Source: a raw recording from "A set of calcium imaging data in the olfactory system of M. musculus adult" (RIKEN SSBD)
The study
The collection holds in vivo two-photon GCaMP recordings from sensory neuron cell bodies, their axon terminals in glomeruli, and mitral/tufted cell dendrites and cell bodies. It was made to compare activity during nasal airflow (natural breathing, artificial sniffing or continuous flow) and during odors at several dilutions.

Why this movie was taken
It is one trial of many, with increased nasal airflow as the stimulus (rates unknown); another trial in the series used benzaldehyde 1:2000. The strip is labeled olfactory bulb glomeruli; mitral/tufted dendrites as the source are inferred. GCaMP variant and mouse genotype are not given. Artificial sniffing is inferred at one cycle per 0.6 s. Stimulus times are not recorded; onset near 43 s is only inferred from sampled trials of this series. Both panels show the same 485 x 24 µm strip. Top: gray fluorescence, lightly smoothed. Bottom: dF/F against the 36-41 s mean, 4 µm blur: black no change, red +30%, yellow +80%, white +150% or more, blue -25%, cyan -50%. The 267 frames, 0.105 s apart, each average 3 scans and cover 36.0-63.9 s of a 70 s recording. There is no motion or bleaching correction, so drift can mimic change.

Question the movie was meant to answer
Does glomerular calcium signal change when nasal airflow is increased, and if so where, when and in which direction?

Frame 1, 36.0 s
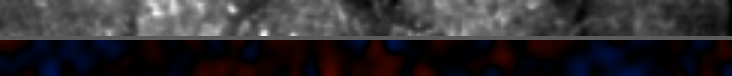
The glomerular layer of a living mouse's olfactory bulb is at rest here, with GCaMP reporting calcium probably in the apical tufts of mitral and tufted cells. Patches of textured neuropil tens of micrometres wide, separated by darker gaps, fit several neighbouring glomeruli, with the gaps probably holding periglomerular cell bodies, vessels or unlabelled tissue. Brighter patches may simply hold more indicator or more dendrite, so resting brightness does not rank their activity.

From other work, each glomerulus collects axons of sensory neurons expressing one odorant receptor. Their glutamate depolarizes the tufts, calcium enters through receptors and voltage-gated channels, and periglomerular and short-axon cells restrain both the terminals and the tufts. Many sensory neurons also respond to air pressure, so airflow alone can drive this circuit. The trial asks whether stronger flow excites glomeruli, suppresses them through inhibition, or does both in different glomeruli.

Now, about 7 s before the inferred onset, calcium sits close to its baseline mean: weak rises and dips are scattered across the strip, and no glomerulus stands out as a whole. These could be spontaneous or sniff-coupled activity, but photon noise and slight tissue movement would look alike in a single frame.

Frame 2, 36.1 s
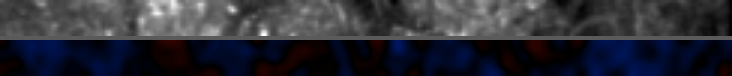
The glomeruli are still at rest, with no response that can be assigned to the tufts. Over this tenth of a second calcium signal slips slightly, to about 5% below baseline in the dim neuropil at one end of the strip and about 4% below in the outermost glomerulus at the other, while the brightest glomerulus and the neuropil beside it stay level. These are small changes, far below the roughly 25-30% steps of the scale.

A shared dip in separate territories could be the trough of a breathing-linked cycle, as sensory input lapses between inhalations, but one frame cannot show a rhythm. Tissue movement explains it less well: the layout has not shifted, and a thin curved outline in the gap beside the dim neuropil, perhaps a process or a vessel edge, stays in place without gaining contrast. At this size photon noise remains an alternative, so the dip is at most a hint that the tufts carry sniff-linked input before any stimulus.

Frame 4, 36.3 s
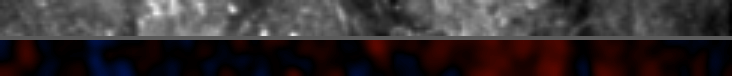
Calcium now turns upward in two neighbouring territories, as a weak swing rather than a response. The dim neuropil climbs from about 5% below baseline to 3% above within 0.2 s, and the glomerulus beyond the central dark gap, which I will call the central glomerulus, goes from about 2% below to 4% above. The outermost glomerulus at the other end recovers to baseline, whereas the brightest glomerulus does not move.

This precedes the inferred onset by nearly 7 s, so it is probably not the response to increased flow. One explanation is a sniff: each inhalation would deliver a small volley of glutamate from airflow-sensitive axons, and GCaMP can rise this fast. A dip becoming a rise in 0.2 s would fit part of a 0.6 s sniff cycle, but only a repeat at that interval would support it. The curved outline beside the dim neuropil stays in place and gains slightly in contrast as the signal rises, as it would if it were a labelled process filling with calcium, so a focus shift is not needed to explain the swing.

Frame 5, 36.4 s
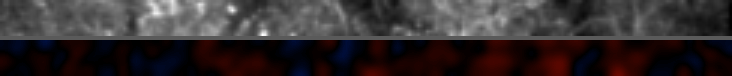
The weak rise holds for this tenth of a second instead of building into a response. The dim neuropil stays about 3% above baseline and the upright process at its far border about 4% above, while the central glomerulus eases from roughly 4% to 3%. The brightest glomerulus, the neuropil beside it and the outermost glomerulus remain within 1% of baseline, so whatever drives the swing reaches some territories and not others.

A plateau of one or two frames is what the crest of a small sniff-driven volley would look like at this frame rate: airflow-sensitive axons would release glutamate briefly, and the tufts' calcium would then begin to clear. The curved outline and upright process keep their places, so tissue movement is not an obvious cause. The amplitude is still only a few percent and the pattern is patchy within each territory, so noise cannot be dismissed, and the glomeruli are best read as at rest with perhaps a little sniff-linked input.

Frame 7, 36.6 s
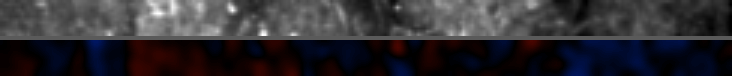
The dim neuropil's calcium is falling again, completing most of one small swing while the glomeruli remain at rest. It drops from about 3% above baseline to 4% below in 0.2 s, the upright process at its border falls with it from 4% above to 5% below, and the central glomerulus returns to baseline. The previous low came about 0.5 s ago, close to the inferred 0.6 s sniff cycle, although one return cannot establish a rhythm.

The brightest glomerulus does something different: it rises by only about 3%, across most of its territory and up to the dark gap that bounds it. Tufts sharing one glomerulus receive common input, so a uniform change is possible, but this one is too small and brief to count as a response. The curved outline dims along with the neuropil around it while holding its place, which fits calcium leaving a labelled process between inhalations better than a shift of focus. Weaker sensory input between sniffs explains such a dip more simply than active inhibition.

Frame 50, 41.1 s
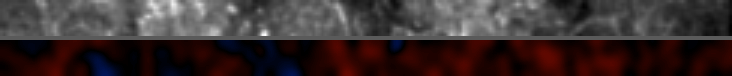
The glomeruli are at rest but clearly paced by the sniff cycle about 2 s before the inferred onset. In the dim neuropil and its upright process, calcium swings about every 0.6 s, with crests near 37.6, 38.1, 38.7, 39.4, 40.0, 40.5 and 41.1 s. Most crests reach only 1-8%, the largest 14%. The central glomerulus, the outermost glomerulus and the slanting process near the central gap follow the same beat at lower amplitude, so airflow-sensitive axons are probably delivering a small glutamate volley with each inhalation. The brightest glomerulus shows no such rhythm, as expected if receptor inputs differ in airflow sensitivity.

Movement explains this poorly: tissue shifts sideways by only about 0.1 µm, and separated territories rise together with the same sign. The curved outline brightens and dims with the neuropil, so it is probably a labelled dendrite. The slanting process reaches about 8% at 40.6 and 41.1 s and returns to baseline between, so it too is pulsing. A weak dip beside the gap bordering the brightest glomerulus lasts about 2 s without the beat and may be slow tissue drift.

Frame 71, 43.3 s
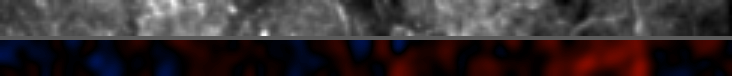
Tufts in the dim neuropil beyond the central glomerulus may now be starting to respond. Small crests on the 0.6 s beat continue at 41.7 and 42.4 s, then the signal sits about 5-8% below baseline from 42.6 to 43.2 s with only a slight upswing at 42.9 s. Within about 0.1 s it then climbs to about 10% above baseline, up to 17% locally, and the upright process that bounds it goes from about 7% below to 14% above. The jump of nearly 20 points is larger than the usual rise between frames, and the curved process brightens with it.

Near the inferred onset, this would fit stronger airflow driving glutamate release from pressure-sensitive axons onto these tufts. At this size it only matches the largest resting crest, so persistence is needed to tell them apart; a tissue jolt is unlikely, because nothing has shifted. The other glomeruli change by only a few percent so far. A compact spot at the central glomerulus's far edge rises by nearly 20% at 42.6 s and fades by 43.3 s; it may be a spontaneously active periglomerular cell.

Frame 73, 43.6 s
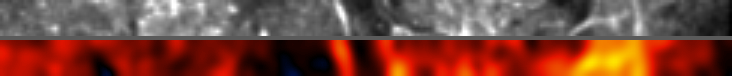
The tufts are now responding, most strongly in the neuropil beyond the central glomerulus. Their signal climbs from about 10% to 60% on average, and to nearly 80% locally, within 0.2 s, while the territory and the upright process bordering it hold their positions, so calcium entry explains this and a tissue jolt does not. Stronger airflow is probably making pressure-sensitive axons release glutamate there, with voltage-gated channels amplifying tuft calcium. The curved process brightens in step and shows a branch, as expected of a dendrite.

One frame after that first rise the central glomerulus, the brightest glomerulus and its outer neighbour begin to follow, and by 43.6 s they stand at about 22%, 15% and 19%. Recruitment is therefore broad but very unequal, as it would be if each receptor's axons differ in airflow sensitivity. The neuropil just before the central gap stays near baseline, through weak input or offsetting inhibition. The slanting process and a compact spot on either side of that gap also brighten, by about 30% or more, probably as active dendrites or periglomerular cells.

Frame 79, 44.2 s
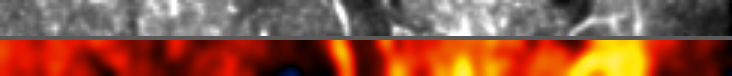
The tufts' calcium response persists and pulses, suggesting a second volley of airflow input on top of calcium left from the first. In the strongest neuropil, beyond the central glomerulus, the average signal falls from about 62% to 43% by 43.9 s, then climbs to about 78% by 44.2 s, with local values near 100%. The neuropil past the upright process dips and recovers with it at a much lower level, and so do the slanting process and the brightest glomerulus's outer neighbour, which swings from 27% to 17% and back. The crests fall on the same 0.6 s beat as before the response, so stronger airflow seems to enlarge each sniff's volley and add a sustained rise beneath. Structures hold their positions, so movement explains little of this.

The central glomerulus instead holds at 33-35% with almost no trough, then builds to about 45%, with a hot spot on a bright process, perhaps a dendrite, near 85%. Its inputs may be less sniff-locked, or slower calcium and GCaMP decay may merge its pulses. The brightest glomerulus stays weak at 13-19%, and the neuropil before the gap rises by only about 5%, so recruitment remains glomerulus-specific with no suppression.

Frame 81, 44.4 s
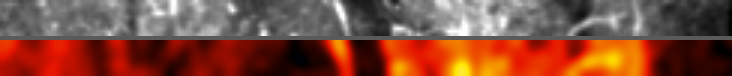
The tufts are letting go of their second pulse, as expected if airflow-driven glutamate release pauses between sniffs. In the strongest neuropil, beyond the central glomerulus, the average signal falls from nearly 80% to just over 50% in 0.2 s, lasting longest along the branched dendrite. The neuropil past the upright process drops with it, from about 16% to 8%, and the outer neighbour and brightest glomerulus weaken slightly. The processes stay in place and in focus, so calcium clearance, perhaps hastened by periglomerular inhibition, explains this better than movement.

The central glomerulus barely joins the fall: it holds near 43-45%, and its hot spot stays above 80%. Since its neighbour's signal can drop this fast, slow GCaMP decay alone, as I offered at 44.2 s, is a weaker explanation for its missing trough. Longer-lasting or later input, or slower calcium clearance, is more likely. The neuropil before the gap stays about 5% above baseline, without suppression.

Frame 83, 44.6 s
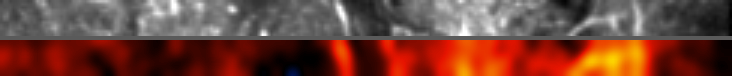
The glomeruli are now slightly out of step: the strongest tufts begin a third pulse while the central glomerulus is still letting go. In the neuropil beyond it, the signal bottoms out near 43% at 44.5 s, then recovers to just over 50%, and to nearly 60% along the upright process. This trough comes about 0.6 s after the last, again on the beat of the sniff cycle, as expected of sniff-paced glutamate release.

The central glomerulus falls from about 43% to 31% and its hot spot from about 80% to 55%, so it does relax, but its low point comes a frame later than its neighbour's. That fits slightly later or longer-lasting input, or somewhat slower calcium clearance; one cycle cannot separate them.

The brightest glomerulus sinks to about 9%. Its outer neighbour falls from 23% to 14% over 0.2 s, no faster in proportion than the strongest neuropil fell after its crest, so this looks like the same between-sniff clearance. The neuropil before the central gap stays slightly above baseline, with no sign of inhibition.

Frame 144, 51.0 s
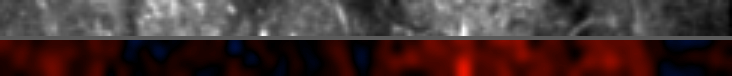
Between 44.6 s and 51.0 s the tufts' response shrinks quickly and then settles into steady, smaller pulses. In the strongest neuropil, beyond the central glomerulus, the cycle average falls from about 50-60% to 15% by about 47.5 s and then stays there. From 47.9 s each 0.6 s sniff brings a crest near 25% and a trough of about 5-10%, the latest crest at 50.8 s. The pulses remain nearly twice their resting size, so the extra airflow probably continues while receptor adaptation or presynaptic inhibition of the axons cuts glutamate release. After prolonged odor, such habituation has been traced mainly to reduced peripheral input (PMC4585128).

The outer neighbour, the slanting process and the central glomerulus keep pulsing too, at about 5-20%, while the brightest glomerulus is nearly back at rest. The branched dendrite and upright process dim without moving, so calcium has left them. The central glomerulus still crests slightly late: its neighbour peaks at 50.8 s and it peaks at 50.9 s, near 15%. The neuropil before the central gap averages within about 1-2% of baseline; its scattered dips are no evidence of inhibition.

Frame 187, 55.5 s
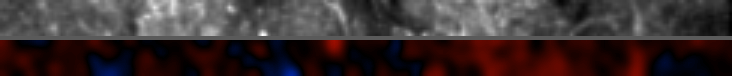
Until about 54.5 s the tufts go on answering each sniff, and only in the last second does the response run down almost to rest. In the strongest neuropil, beyond the central glomerulus, crests reach about 35% at 51.4 s and 27% at 52.0 s, then 18-24% until 54.5 s, always about 0.6 s apart, over a floor that sinks from about 10% to 3%. The 55.0 s crest is 13%, the trough at 55.3-55.4 s is at baseline, and the next crest, now beginning, is only about 4%. Gradual adaptation explains the slow sag; withdrawal of the extra flow would explain the quicker final loss, though stimulus times are missing.

The central glomerulus pulses at about 10% until 54.5 s, when it crests together with its neighbour. Around 55.0 s it crests about 0.2 s late, so its lag varies at this low amplitude; its hot spot has faded. Dips before the central gap average under 3% and argue against lasting suppression. The slanting process still pulses with the others, reaching about 17% at 54.4 s and 13% at 55.0 s, so it carries calcium activity and is not merely drifting.

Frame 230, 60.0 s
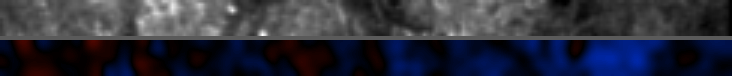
The tufts' excitation ends and their calcium signal falls below its pre-stimulus level. In the neuropil that responded most, beyond the central glomerulus, the signal crosses baseline near 55.7 s, reaches about 12% below by 56.5 s and stays there; the upright process sinks about 15% below. The central glomerulus settles 3-6% below, while the brightest glomerulus returns to baseline and its outer neighbour hovers around it. The 0.6 s swing shrinks to about a quarter of its resting size.

The deficit is deepest where excitation was strongest and absent in the bright glomerulus, so uniform bleaching does not explain it. Sensory axons left adapted, or periglomerular inhibition outlasting the response, would lower both the tonic signal and the sniff pulses in this way. The branched dendrite and upright process fade in place, without a sideways shift of more than about 0.3 µm, as they would if resting calcium fell. A slow change of focus may contribute, since a different thin process brightens briefly at the edge of the low region near 59-60 s, so suppression remains a strong possibility and is not proven.

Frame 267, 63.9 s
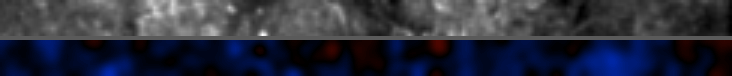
The tufts end the recording unexcited, and the neuropil that responded most, beyond the central glomerulus, remains about 10-16% below its pre-stimulus level, the central glomerulus about 5%. The deficit has neither recovered nor deepened much over these 4 s, far longer than a sniff trough. A faint 0.6 s swing persists, about a quarter of its resting size in the strongest neuropil, so sniff-linked input is weakened but probably not abolished.

The upright process and part of the branched dendrite can still be made out, dimmer and in their old places, which favours lower resting calcium over tissue leaving the focal plane. Reduced tonic input or lingering inhibition fits best. The brightest glomerulus and its outer neighbour end only 2-5% below baseline, so a small share from bleaching or drift is possible.

Overall, glomeruli showed unequal, sniff-paced excitation from about 43.3 s, large for some 3-4 s, smaller and steady until about 54.5 s, and over by about 55.7 s. If stronger airflow drove it, the effect is excitatory and glomerulus-specific, followed by a decrease after excitation ends that is probably biological.

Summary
Each glomerulus gathers axons from sensory neurons sharing one odorant receptor. Airflow can activate pressure-sensitive axons, and their glutamate raises calcium in what are probably mitral and tufted cell dendrites. From 36.0 to about 43.2 s the tufts stayed near baseline, but the neuropil beyond the central glomerulus, and more weakly the central and outermost glomeruli, already pulsed every 0.6 s with the inferred sniff. At 43.3-43.6 s calcium in that neuropil jumped to about 60%, and to nearly 80% at 44.2 s (about 100% locally). The central glomerulus reached about 45%, the brightest glomerulus and its outer neighbour about 20-27%, and the neuropil before the central gap only about 5%. Pulses kept the pre-stimulus beat throughout.

The response shrank to a cycle average near 15% by about 47.5 s, then continued as steady pulses with crests mostly of 18-27% until about 54.5 s. This favours continuing airflow with adapted input. Excitation ended near 55.7 s, and the signal then stayed below baseline until 63.9 s.

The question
The movie answers largely. Signal rises from 43.3 s, strongest beyond the central glomerulus, moderately in the central glomerulus, weakly in the brightest glomerulus and its outer neighbour. It persists as smaller pulses and ends near 55.7 s, about 12 s after it began. The direction is upward. A later decrease of about 12% in the strongest neuropil and 5% in the central glomerulus follows the pattern of the earlier excitation, so bleaching alone does not explain it, but axial focus was not measured. In a benzaldehyde trial of the same field the brightest glomerulus and the neuropil before the gap responded strongly, so their weak airflow response is not poor labelling, and the strongest airflow neuropil ended within about 2% of baseline. Because stimulus times and flow rates are absent and this is one airflow trial, the movie cannot establish that increased airflow caused the rise.

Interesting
1. The strongest tufts lose most of their response within about 4 s, then pulse steadily at nearly twice the resting amplitude. Receptor adaptation or presynaptic inhibition of the axons could set this lower gain; odor habituation has been traced mainly to the periphery (PMC4585128). The time course is clear, the cause is not. Imaging axon terminals alongside tufts, with and without GABA-B blockade, would separate them.

2. The central glomerulus crests on average about 0.04 s after its neighbour, before the stimulus as well as during it. Glomeruli may occupy different sniff phases because their inputs differ, and mitral and tufted cells vary in latency (PMC6597857), but slower calcium decay could also do this. Confidence is moderate, as the lag is shorter than one frame. Faster imaging aligned to recorded airflow would test it.

3. In the strongest neuropil, signal drops below baseline within about 0.8 s of 55.7 s and its sniff pulses shrink to about a quarter of resting size. Across the strip the deficit scales with the earlier response, which favours adapted input or lingering inhibition over drift. Confidence is moderate. A calcium-insensitive reference dye with motion correction should be tried first, then periglomerular silencing.

